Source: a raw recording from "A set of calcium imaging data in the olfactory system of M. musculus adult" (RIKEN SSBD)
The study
In vivo two-photon GCaMP imaging of the adult mouse olfactory system (sensory neuron cell bodies, their axon terminals in glomeruli, and mitral/tufted cells). The collection compares activity during nasal airflow (natural breathing, artificial sniffing or continuous flow) and during odors at several dilutions.

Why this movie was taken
It is trial 1 at airflow rate 50 (probably mL/min) in field posterior2, one of a series of repeated trials at rates including 50, 100, 200 and 300. It films mitral/tufted cell dendrites in olfactory bulb glomeruli of a living mouse; the GCaMP variant is not recorded. Both panels show the same 509 x 509 µm field (1.99 µm per pixel). Left: GCaMP fluorescence in gray, lightly smoothed. Right: dF/F against the 0-9 s mean, blurred; black no change, red to yellow to white increases, blue to cyan decreases. There are 104 frames, 0.429 s apart, each a 3-frame running mean, covering 0.0-44.2 s. Stimulus times are not recorded; onset near 13 s is inferred from other sampled trials in the series, and the end is unknown. There is no motion or bleaching correction, and sniffs cannot be resolved; fast flicker or banding may be aliasing.

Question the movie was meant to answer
Does fluorescence in the glomerular dendrites change during the recording with nasal airflow at this rate, and if so where, when and in which direction?

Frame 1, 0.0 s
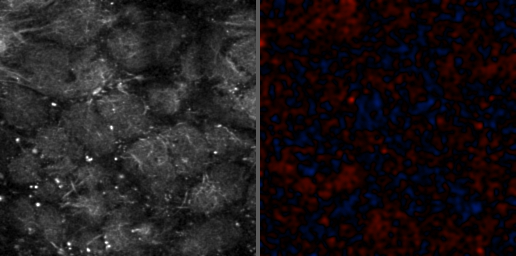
The mitral and tufted cells of this olfactory bulb are near their resting level of activity, with only weak fluctuations in dendritic calcium. Their apical dendrites branch into tufts inside glomeruli, seen here as rounded territories of hazy GCaMP-filled neuropil, many 60-100 µm across, with brighter dendritic strands running through and between them. The darker seams probably hold unlabelled periglomerular cells and vessels; the small, very bright dots may be autofluorescent granules, so I would not read them as activity.

In other work, each glomerulus collects axons from sensory neurons expressing one odorant receptor. These release glutamate onto the tufts, while local interneurons inhibit both the axon terminals and the tufts. Many sensory neurons also respond to the mechanical force of air, so flow without added odor can either excite a glomerulus or, through inhibition, suppress it. This trial tests which happens at a low flow rate.

Against the 0-9 s mean, dF/F is a faint mosaic of rises and falls. Some patches approach glomerular size: tufts toward one corner and in the lower-left group sit slightly above their mean, and a central glomerulus slightly below. These could be spontaneous or breathing-related activity, but noise or slight movement could produce them too.

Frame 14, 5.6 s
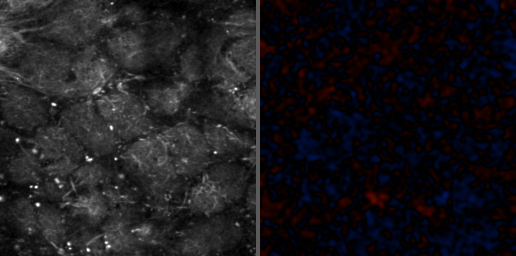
The mitral and tufted cells stay near rest, with small calcium fluctuations that come and go in different glomeruli and no sustained response. In the lower-left group, one glomerulus rises faintly near 1.7 s and is slightly below its mean by 3.9 s. A compact patch in a neighbouring tuft rises near 2.6 s, and the glomerulus beside it near 3.9 s; both are lost within about a second. The central glomerulus returns to its mean after its weak dip, and the small rise near the lower centre at 5.6 s is new.

Because these rises follow single territories at different times, they probably include spontaneous or breathing-driven bursts shared among sister cells of one glomerulus, though noise or movement could contribute. The flat-edged patch at 2.6 s could be a brief transient caught partway through a scan. The inferred airflow onset is still seconds away, so this flicker sets the level a later response must exceed.

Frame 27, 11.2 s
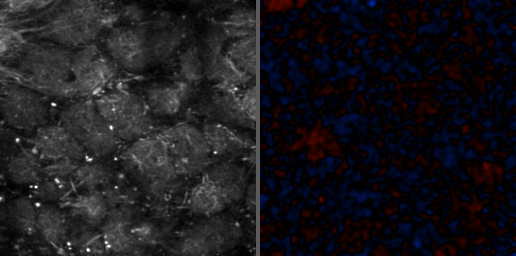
The mitral and tufted cells are still at rest, but their brief calcium rises now fit single glomeruli more clearly. At 6.4 s the strand-rich tuft in the lower-left group and a glomerulus near the upper centre rise weakly. At 7.3 s one glomerulus just above the centre rises across nearly its whole territory, then largely fades by 8.6 s. At 11.2 s a left-hand glomerulus that was slightly below its mean at 6.4 s is above it, as is one beside the strand-rich tuft on the right.

This match to glomerular outlines strengthens the case for real activity: sister cells probably share bursts of sensory input, synchronised by the dendritic coupling known from other work. The left glomerulus's swing could reflect changing excitation and local inhibition, or slow breathing-related fluctuation. The weaker, diffuse rise at 9.4-10.3 s could be drift or movement. Nothing is sustained, so there is no airflow response yet.

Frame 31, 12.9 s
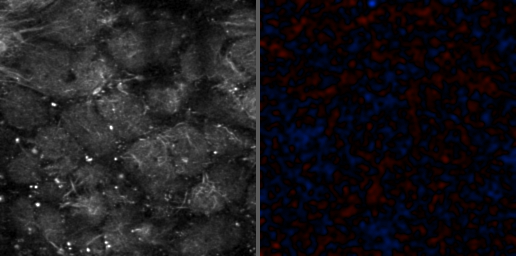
The left-hand glomerulus completes a brief calcium burst and its mitral/tufted tuft returns to rest. Nearly its whole territory stays modestly above baseline from 11.2 to 12.0 s, then drops abruptly to about its mean by 12.4 s. The glomerulus beside the strand-rich tuft on the right is raised at 11.2 and 11.6 s but has faded by 12.0 s, so the two overlap without ending together. Different inputs probably drive them, with sister cells inside each sharing one burst. The running mean can stretch a single-frame transient into a plateau like this, so the true burst may be shorter.

By 12.9 s the left tuft lies slightly below its mean. That could be local inhibition after the burst, but the dip is weak enough to be noise. The faint rises now scattered across the upper field ignore glomerular borders, and suggest slight movement or drift more than shared activation. At the edge of the inferred airflow onset, no sustained response has appeared.

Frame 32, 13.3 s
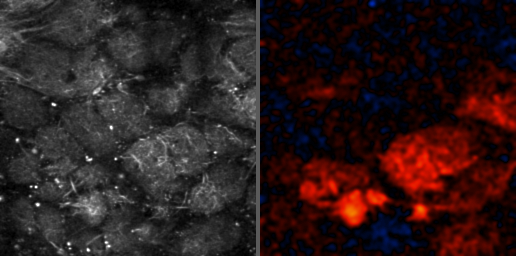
A subset of glomeruli switches on together: their mitral and tufted cells go from rest to a clear calcium rise within one frame step, far above the earlier flicker. The strand-rich tuft in the lower-left group rises most, by about 40%, with weaker rises in its neighbours. The large pair of adjoining glomeruli right of centre fills almost to its borders, more strongly in its left member, and tufts at the right edge join in. A compact spot below the pair may be a small tuft or a juxtaglomerular cell.

The timing fits the inferred airflow onset. Air probably excites mechanosensitive sensory neurons, whose glutamate depolarises the sister dendrites of each glomerulus. Drift is unlikely, because the rises follow glomerular outlines. Most upper glomeruli stay near baseline, but scan timing explains this better than receptor selectivity: the response strengthens down the field, as if air arrived partway through a scan, and in one of three repeat trials the upper glomeruli are already active at this moment. The running mean blurs the exact onset and may hide the full size of the rise. A weak dip at the lower centre is barely outside its resting fluctuation, so it is not yet evidence of airflow-driven suppression.

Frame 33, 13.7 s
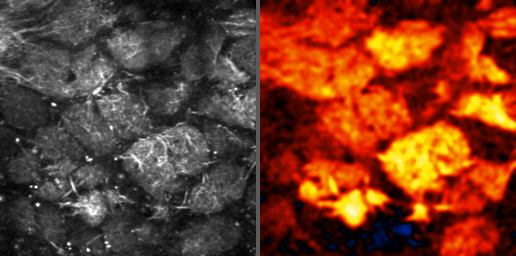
Activation now spreads through most of the field: mitral and tufted cells in the upper glomeruli go from near baseline to strong calcium rises in one step, while those already active climb further. The upper-centre glomerulus and the adjoining pair right of centre are among the strongest; broad upper-left tufts and two central glomeruli rise more moderately. Strands and neuropil brighten in raw fluorescence while the seams stay dark, arguing against drift.

A scan running downward explains why the lower field showed the onset first. Input strength or delay may still matter, since the central glomeruli lagged tufts at similar height.

Air probably drives many receptor channels at once, with sister cells recruited together. The glomerulus at the left edge stays near baseline. A small lower-centre territory falls further, to about 10% below its mean, just as its neighbours rise; that opposite course in one compact place favours local inhibition, though it is still shallow.

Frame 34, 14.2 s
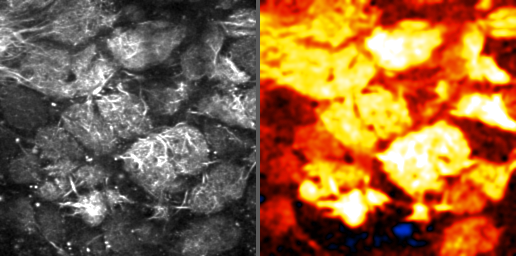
The mitral and tufted cells are still increasing their calcium, and the response deepens in glomeruli already recruited more than it spreads. The upper-centre glomerulus, the adjoining pair right of centre, the right-edge tuft and the strand-rich lower-left tuft remain strongest and largely reach the top of the display scale, so their peaks cannot be ranked. The upper-left tufts and two central glomeruli climb steeply to a high level, so the central lag I noted was brief. Weaker rises reach some left-side glomeruli.

Sustained air-driven input probably keeps sister dendrites depolarised while calcium and GCaMP signal build up. The running mean would also turn an abrupt onset into a ramp of about three frames, so this climb need not be gradual recruitment.

The left-edge glomerulus is still only about 10% above baseline, consistent with weak input or strong inhibition. The lower-centre dip deepens to about 16% below its mean within one small territory while its neighbours climb, which fits inhibition by local interneurons driven by the same airflow; loss of tonic input is the main alternative.

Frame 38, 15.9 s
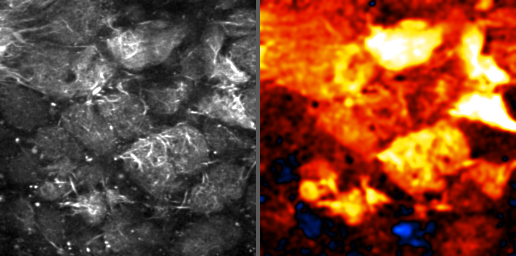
Mitral and tufted cells across the field reach their calcium peak near 14.6 s, then diverge: many glomeruli relax quickly while a few hold their response. The upper-left tufts and the two central glomeruli ease from 15.0 s and fall steeply by 15.9 s, the lower-left group loses much of its rise, and the weak left-side responses return to near baseline. The upper-centre glomerulus and the right-edge tufts stay at or near the top of the scale; the adjoining pair is intermediate.

Excitatory drive is probably falling in the fast group, through sensory adaptation, presynaptic inhibition or a breathing-linked pause, and persisting elsewhere. Saturation could hide some decline in the sustained glomeruli.

Two territories move the other way. The lower-centre dip reaches about a quarter below its mean at 15.0-15.4 s, and the glomerulus near the lower-left corner, just below the lower-left group, dips by about 6%. Both fall as their neighbours peak, and both do so at the same time in three repeat trials, which makes airflow-linked suppression, probably by local interneurons, much likelier than movement; loss of tonic input remains possible.

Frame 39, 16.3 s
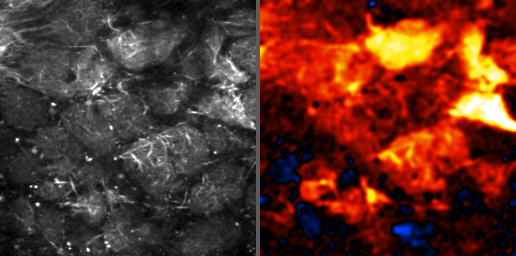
Mitral and tufted cells across most of the field are losing dendritic calcium together, so the decline now includes glomeruli that had seemed to hold. The upper-centre glomerulus and the upper right-edge tuft drop below the top of the scale, the adjoining pair falls steeply, and the strand-rich lower-left tuft fades. Only the lower right-edge tuft stays near the display ceiling. My split into fast and sustained groups now looks more like a difference in decay timing, partly hidden by saturation.

A shared loss of sensory drive is probable, through adaptation, feedback inhibition or a change in airflow or breathing. Within the pair, branches stay higher than the neuropil between them, perhaps because thicker dendrites clear calcium more slowly or unresponsive neuropil dilutes the signal.

Both lower dips persist, a left-side territory falls further below its mean, and parts of the lower-right glomerulus go from raised to slightly below. Inhibition outlasting excitation could explain this, but movement remains possible.

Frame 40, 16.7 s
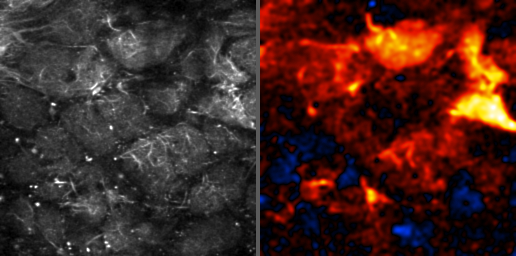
Mitral and tufted cells keep clearing dendritic calcium, and neuropil empties faster than the branches running through it. The adjoining pair loses most of its diffuse rise while its forked strands stay visible, and the central glomeruli are almost back to baseline. The upper-centre glomerulus and right-edge tufts also fall but remain highest. A dendrite-like process above the upper-centre glomerulus and upper-left strands stay raised too, so the branch pattern is not unique to the pair; slower calcium clearance in thick dendrites or dilution within mixed neuropil could explain it.

The spot below the pair that lit up at onset has nearly faded, but a small patch between the pair and the strand-rich lower-left tuft loses only about a fifth of its rise in this step. Its fan of fine processes favours a small tuft or a juxtaglomerular cell, probably with stronger drive or slower calcium clearance.

The lower-right glomerulus now dips across much of its territory, and the left-side dip spreads, while the one below the lower-left group weakens. These separate courses suggest local inhibition or lost tonic input over a field-wide artefact, but local movement remains possible.

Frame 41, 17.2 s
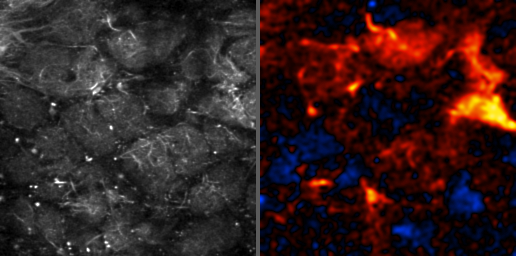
Mitral and tufted cells keep losing dendritic calcium, and the upper-centre glomerulus now joins the fast phase. Its diffuse neuropil rise roughly halves in one step, while the process entering from above and a few internal branches stay higher, repeating the pattern in the adjoining pair. Slower calcium clearance in thick dendrites or dilution by unresponsive neuropil remains the likely reason. The upper right-edge tuft also fades. The lower one loses about a third of its rise yet stays the most active tuft, so it follows the others with a delay, probably because its sensory input was stronger or adapted later. The small patch beside the strand-rich tuft and a short process beneath the upper-left tufts also fall, but more slowly than neuropil.

One central glomerulus, strongly excited around 14.6 s, now slips slightly below its mean in patches, and the left-side dip spreads through more of its territory. Inhibition outlasting excitation, or loss of tonic breathing-driven input, could cause this undershoot. The central dip is still weak enough to be bleaching or movement.

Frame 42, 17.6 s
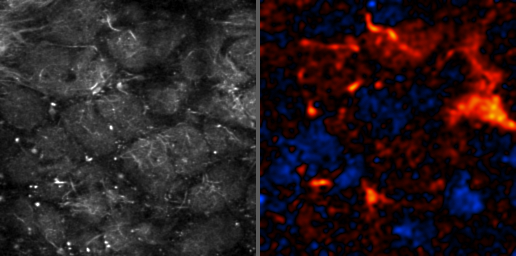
The last strongly active mitral and tufted cells are still losing dendritic calcium. The lower right-edge tuft drops from about 67% to 40% above baseline, continuing a steep decline that began after 15.9 s; its decay is delayed but otherwise like the others. The upper-centre neuropil dims close to baseline while the process entering from above and its diagonal continuation stay raised.

The adjoining pair's strands have now almost faded, so slow recovery is not shared by all thick branches. The persistent ones may belong to more strongly driven cells. A slight focal shift could also keep thin, bright structures raised, but the same branches outlast their neuropil in three repeat trials, which favours real calcium.

The central dip grows more coherent and reaches the small rounded glomerulus to its right, both excited about three seconds earlier but now slightly below their means. Such quick, local spread argues against bleaching. Inhibition outlasting excitation or lost tonic input is probable; the left-side and lower-right dips persist alongside it.

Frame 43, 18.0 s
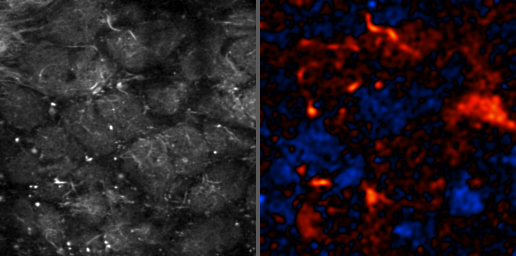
The airflow response is nearly over in most mitral and tufted cells, but the glomerulus near the lower-left corner, which was slightly suppressed while its neighbours peaked, now becomes active. Its tuft crosses its mean by 17.6 s and reaches about 15% across a compact territory at 18.0 s, while the lower right-edge tuft keeps falling and the upper right-edge tuft and its strands sink almost to baseline. A rise that starts as the neighbours go quiet suggests release from lateral inhibition, though a separate sensory drive is possible; the running mean means more frames are needed to tell a brief transient from a sustained response.

The central dip now covers the small rounded glomerulus more fully, and the left-side and lower-right dips hold, consistent with inhibition or lost tonic drive in those territories rather than silencing of the whole field. The upper-centre process and the small patch beside the strand-rich tuft keep declining slowly, as calcium clearance predicts.

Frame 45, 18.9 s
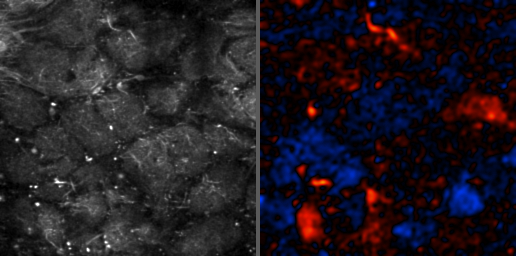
The glomerulus near the lower-left corner is still building its calcium response, while the airflow response elsewhere keeps decaying. Its tuft strengthens at 18.5 s and again at 18.9 s, to about 27% above baseline. A single-frame burst under the running mean would plateau rather than climb, so its mitral and tufted cells are receiving continued or repeated input. The same climb occurs at this time in three repeat trials, so it belongs to the airflow response and not to the irregular bursts seen before airflow. At the highest flow rate, where the neighbours stay strongly active, this glomerulus remains suppressed at this time, which favours release from inhibition over delayed sensory drive.

The lower right-edge tuft roughly follows the others down but keeps a modest rise, and the upper right-edge tuft has reached baseline. The short process beneath the upper-left tufts, the strand above them and the upper-centre process, which had outlasted their neuropil, all keep fading, which fits slow calcium clearance.

The lower-right dip stays compact and the central and left-side dips persist, consistent with prolonged inhibition or lost tonic drive, though neither is proven.

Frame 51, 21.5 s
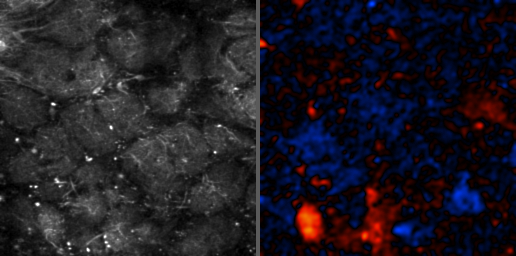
A late, local phase of activity is replacing the field-wide airflow response. The glomerulus near the lower-left corner keeps building dendritic calcium until about 20.2 s and then holds near 40%, its tuft also brightening in raw fluorescence, while a second territory at the lower centre strengthens more weakly and stays raised. A plateau of over a second fits sustained or repeated input to their mitral and tufted cells. Air is probably still flowing: in trials at higher rates the field is still elevated at this time, and the corner glomerulus stays suppressed at the highest rate and is barely raised at the middle one. So release from lateral inhibition as the neighbours adapt fits better than a rebound after airflow.

The lower right-edge tuft continues its slow decay, and the upper-centre process fades to near baseline, as slow calcium clearance predicts. Two compact spots on the left hold until about 20.6 s, then weaken together. One is a soma-sized body beside a bright granule that itself does not shift, and both stay raised in repeat trials, so they are probably persistently active juxtaglomerular cells or processes, not movement.

The left-side dip partly recovers but the lower-right dip persists, suggesting that inhibition or lost tonic drive ends at different times in different glomeruli.

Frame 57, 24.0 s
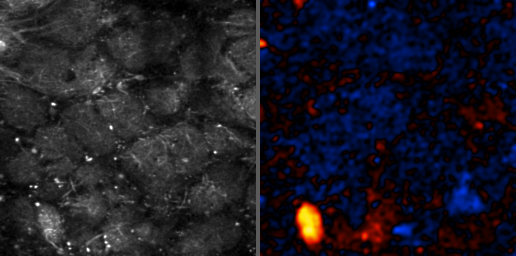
The glomerulus near the lower-left corner receives a second wave of excitation while activity elsewhere keeps subsiding. Its mitral and tufted cells hold a fairly steady calcium level until about 23.2 s, then climb in two steps from about 45% to 81% by 24.0 s, and the tuft brightens clearly in raw fluorescence. A climb after a plateau means renewed or strengthened input rather than one slowly decaying burst; the sister dendrites rise together across the whole territory.

This step recurs at the same time in three repeat trials. At higher flow rates, glomeruli that had stayed excited fall from about 23 s just as this one climbs, so airflow probably stops near 23 s and the glomerulus gives an offset response, perhaps through rebound or disinhibition. Offset responses are known in a small minority of bulb glomeruli with odors (PMC3578271). The lower-centre territory, weaker since 21.4 s, has stopped falling.

The lower right-edge tuft decays to a faint remnant, and the compact spots on the left fade. The lower-right dip stays confined to its glomerulus, as local inhibition or lost tonic drive would predict. A shallow fall of a few percent now also covers the upper and central field; it recurs in repeat trials, so a common undershoot after excitation is likelier than bleaching or focal drift.

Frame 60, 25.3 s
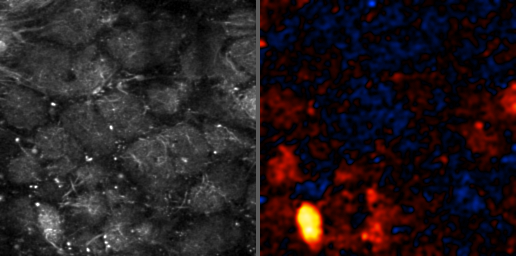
Mitral and tufted cells in several separate glomeruli begin a new, weaker round of excitation while the one near the lower-left corner climbs to its highest calcium, just over 100% above baseline, at 24.9 s and then holds. A left-side glomerulus starts to rise at 24.5 s and reaches about 18% by 25.3 s. A right-edge tuft joins from 24.9 s, the lower-centre territory recovers, and a patch in the lower-left group and the left-edge glomerulus higher up rise faintly. The same set of glomeruli rises at this moment in three repeat trials, and it includes tufts that rise when the sustained responses end at higher flow rates. That points to a shared offset response to airflow, probably rebound or release from inhibition, instead of a chance breath; the valve time is not recorded, so this stays an inference.

Suppressed territories recover together: the lower-centre dip, about a fifth below its mean at 23.6 s, is almost gone, and the lower-right dip shrinks by half, as if inhibition is lifting or tonic drive returning. A small territory above the corner glomerulus dips by a few percent, too weakly to interpret.

The diffuse fall across the upper and central field also eases, so bleaching cannot explain its reversible part.

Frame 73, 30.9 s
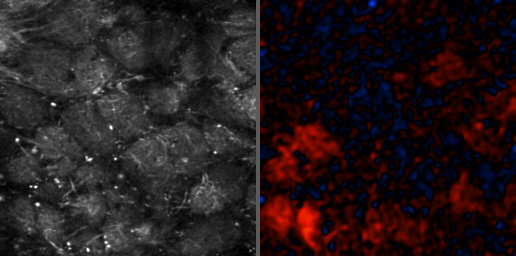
Excitation is moving from one set of glomeruli to another. The glomerulus near the lower-left corner loses calcium from about 25.7 s, and its mitral and tufted cells decline slowly to about 28% by 30.9 s. That took about two seconds in most airflow-driven tufts, so its input is probably fading gradually. The right-edge tuft keeps rising to about 33% at 27.5 s before it falls, and the lower-centre patch peaks near 25.7 s, then weakens into a broad, shallow rise. The neighbouring territory that had been suppressed since airflow onset swings to about 10% above its mean. Meanwhile the tuft beside the corner glomerulus, another beside the left-side glomerulus and one in the upper right build over seconds, too slowly for the running mean to explain. This pattern recurs almost unchanged in three repeat trials, so it is not spontaneous: it is probably a slow aftermath of airflow, shaped by glomerulus-specific rebound, returning tonic drive or shifting inhibition.

The lower-right glomerulus's long dip reverses to a weak rise by 30.9 s, its branches brighter in raw fluorescence, consistent with inhibition lifting or tonic drive returning and against bleaching. The dip above the corner glomerulus stays at only a few percent, too small and steady to show whether that neighbour inhibits it.

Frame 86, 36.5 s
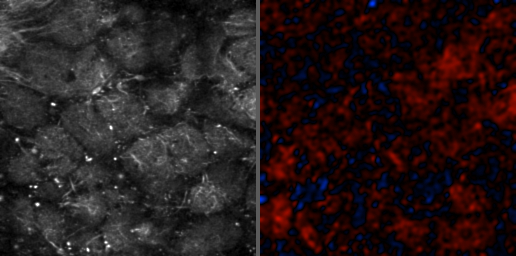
The late local responses in the lower left are ending, and weak activity shifts to the upper right. The mitral and tufted cells of the corner glomerulus lose calcium steadily, keeping only a raised strand by 34.8 s, so their prolonged input has probably been withdrawn. The left-side glomerulus also fades, while its smaller neighbour holds until about 33.5 s before weakening, which again suggests separate drives.

The dip above the corner glomerulus remains a few percent below its mean and hardly changes as that neighbour quietens, so it gives no support for lateral inhibition between the two; movement or lost tonic drive would fit as well. The lower-right glomerulus falls back to near baseline, rises clearly at 34.8 s and weakens again, so its recovery is intermittent.

From 35.6 s the upper-right tuft, its neighbour and the right-edge tuft rise together, perhaps through shared sensory drive. The fainter rise across the upper field by 36.5 s ignores glomerular borders and is absent from three repeat trials, so unlike the earlier responses it is not tied to airflow; breathing, brain state or slight focal drift could cause it.

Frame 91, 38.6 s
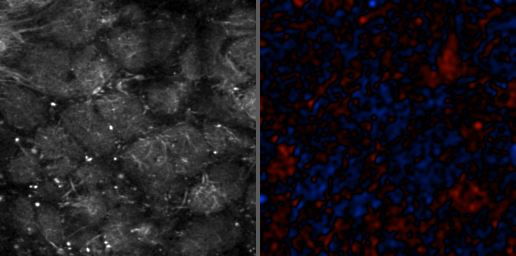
The weak upper-field rise collapses, leaving calcium activity in a few separate glomeruli. Most of the diffuse rise is lost between 36.5 and 37.3 s and the right-edge tuft fades with it, while the upper-right tuft's mitral and tufted cells stay raised within a narrower territory. This weakens the shared drive I proposed at 36.5 s: the upper-right tuft probably has its own sustained input, with a brief field-wide change, from breathing or movement, added on top.

The lower-right glomerulus has another intermittent burst, strongest from 36.9 to 37.8 s, then weaker by 38.6 s. The left-side tuft holds weakly, and the corner glomerulus loses most of its remaining rise.

A shallow dip returns in the central glomeruli from 37.3 s, where an undershoot followed the airflow response, so inhibition or reduced tonic drive is possible. By 38.6 s it spreads patchily into the adjoining pair and lower left, ignoring glomerular borders, so slight focal drift is at least as likely.

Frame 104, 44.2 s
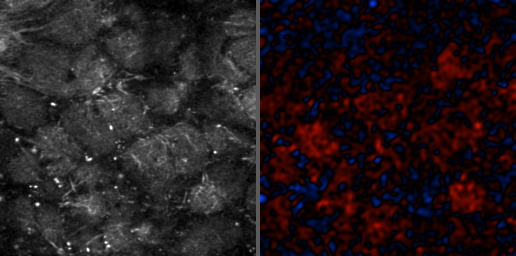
Excitation is returning weakly to several glomeruli as the recording ends. The shallow dips in the central glomeruli, adjoining pair and left-side tufts last until about 41.2 s, ease by 42.5-43.3 s and become small rises by 44.2 s. Their reversal argues against bleaching. A left-side glomerulus goes from below its mean to a clear rise across most of its territory, so its sister mitral and tufted dendrites probably share renewed sensory input; breathing or slow network drive could also lift the weaker, more diffuse areas, as could focal drift.

The lower-right glomerulus nearly quietens at 39.5 s, then flickers before filling its territory from 42.5 s, while the upper-right tuft stays active throughout. These different courses indicate glomerulus-specific drives. A small territory in the lower left stays low, and the upper field does not join.

This late activity is far weaker than the 13-17 s response, which remains the only strong, near-field-wide excitation. With the recording over, a sustained response cannot be distinguished from a brief burst.

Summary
Mitral and tufted cells send apical dendrites into glomeruli, where sensory axons excite them and local interneurons inhibit them; GCaMP reports the resulting calcium. From 0 to 12.9 s the tufts stayed near rest, with weak, brief rises, some confined to single glomeruli. At 13.3 s the lower field switched on, and by 13.7 s most of the field was active, an order that scan timing probably explains; air probably drove mechanosensitive sensory neurons. Calcium peaked near 14.6 s, then fell at different rates: central tufts by about 16.5 s, upper-left tufts by about 17 s, the upper-centre glomerulus by about 17.6 s, and the lower right-edge tuft last, with a remnant until 24 s. A lower-centre territory fell to a quarter below its mean during the response, and other glomeruli dipped after it. The lower-left corner glomerulus, slightly suppressed at the peak, rose from 17.6 s, climbed again at 23.6-24.9 s with several other glomeruli following, and faded by about 34.8 s. Weaker local activity, including bursts in the lower-right glomerulus, continued to 44.2 s.

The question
Fluorescence clearly changes, mainly upward. The step from 12.9 to 13.3 and 13.7 s is a strong, near-field-wide increase that follows glomerular borders, strongest in the upper-centre glomerulus, the adjoining pair, right-edge tufts and strand-rich lower-left tuft. It peaks near 14.6 s and has largely ended by 18.0 s. Decreases are fewer and weaker: the lower-centre dip begins with the response and lasts until about 25 s, while left-side, central and lower-right dips follow it (16.3-18.0 s onward). Three repeat trials at this rate show the same map and timing through about 31 s, so these changes are locked to the stimulus. At higher rates the excitation is held until about 23 s, so the air probably flows from 13 to 23 s and at this low rate the tufts adapt while it continues. Valve times and a no-flow control are still missing, and the display ceiling hides the peak ranking.

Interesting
1. The lower-left corner glomerulus responds against the trend: suppressed at the peak, raised from 17.6 s, then raised further at about 23-25 s. It repeats in every trial at this rate, and at the highest rate stays suppressed until about 24 s. Release from lateral inhibition followed by an offset response is the likeliest reading; offset responses are known in a few bulb glomeruli with odors (PMC3578271). Varying the airflow duration with logged valve times would test it, and imaging sensory terminals would show whether the input itself is late.

2. The lower-right glomerulus was excited, dipped from about 16.7 to 26 s, then rose and burst intermittently. The long dip repeats in the other trials, so drift or bleaching is unlikely; inhibition outlasting excitation, or lost tonic drive, is probable. Local GABA-receptor block with terminal imaging would separate these.

3. Some branches stayed raised from 16.7 s for two to four seconds after neighbouring neuropil had dimmed, and decayed steadily. The same branches do so in repeat trials, so slow clearance in thick dendrites, or stronger drive to a few cells, is likelier than a focal shift. Fast volumetric imaging of sparsely labelled cells would decide.

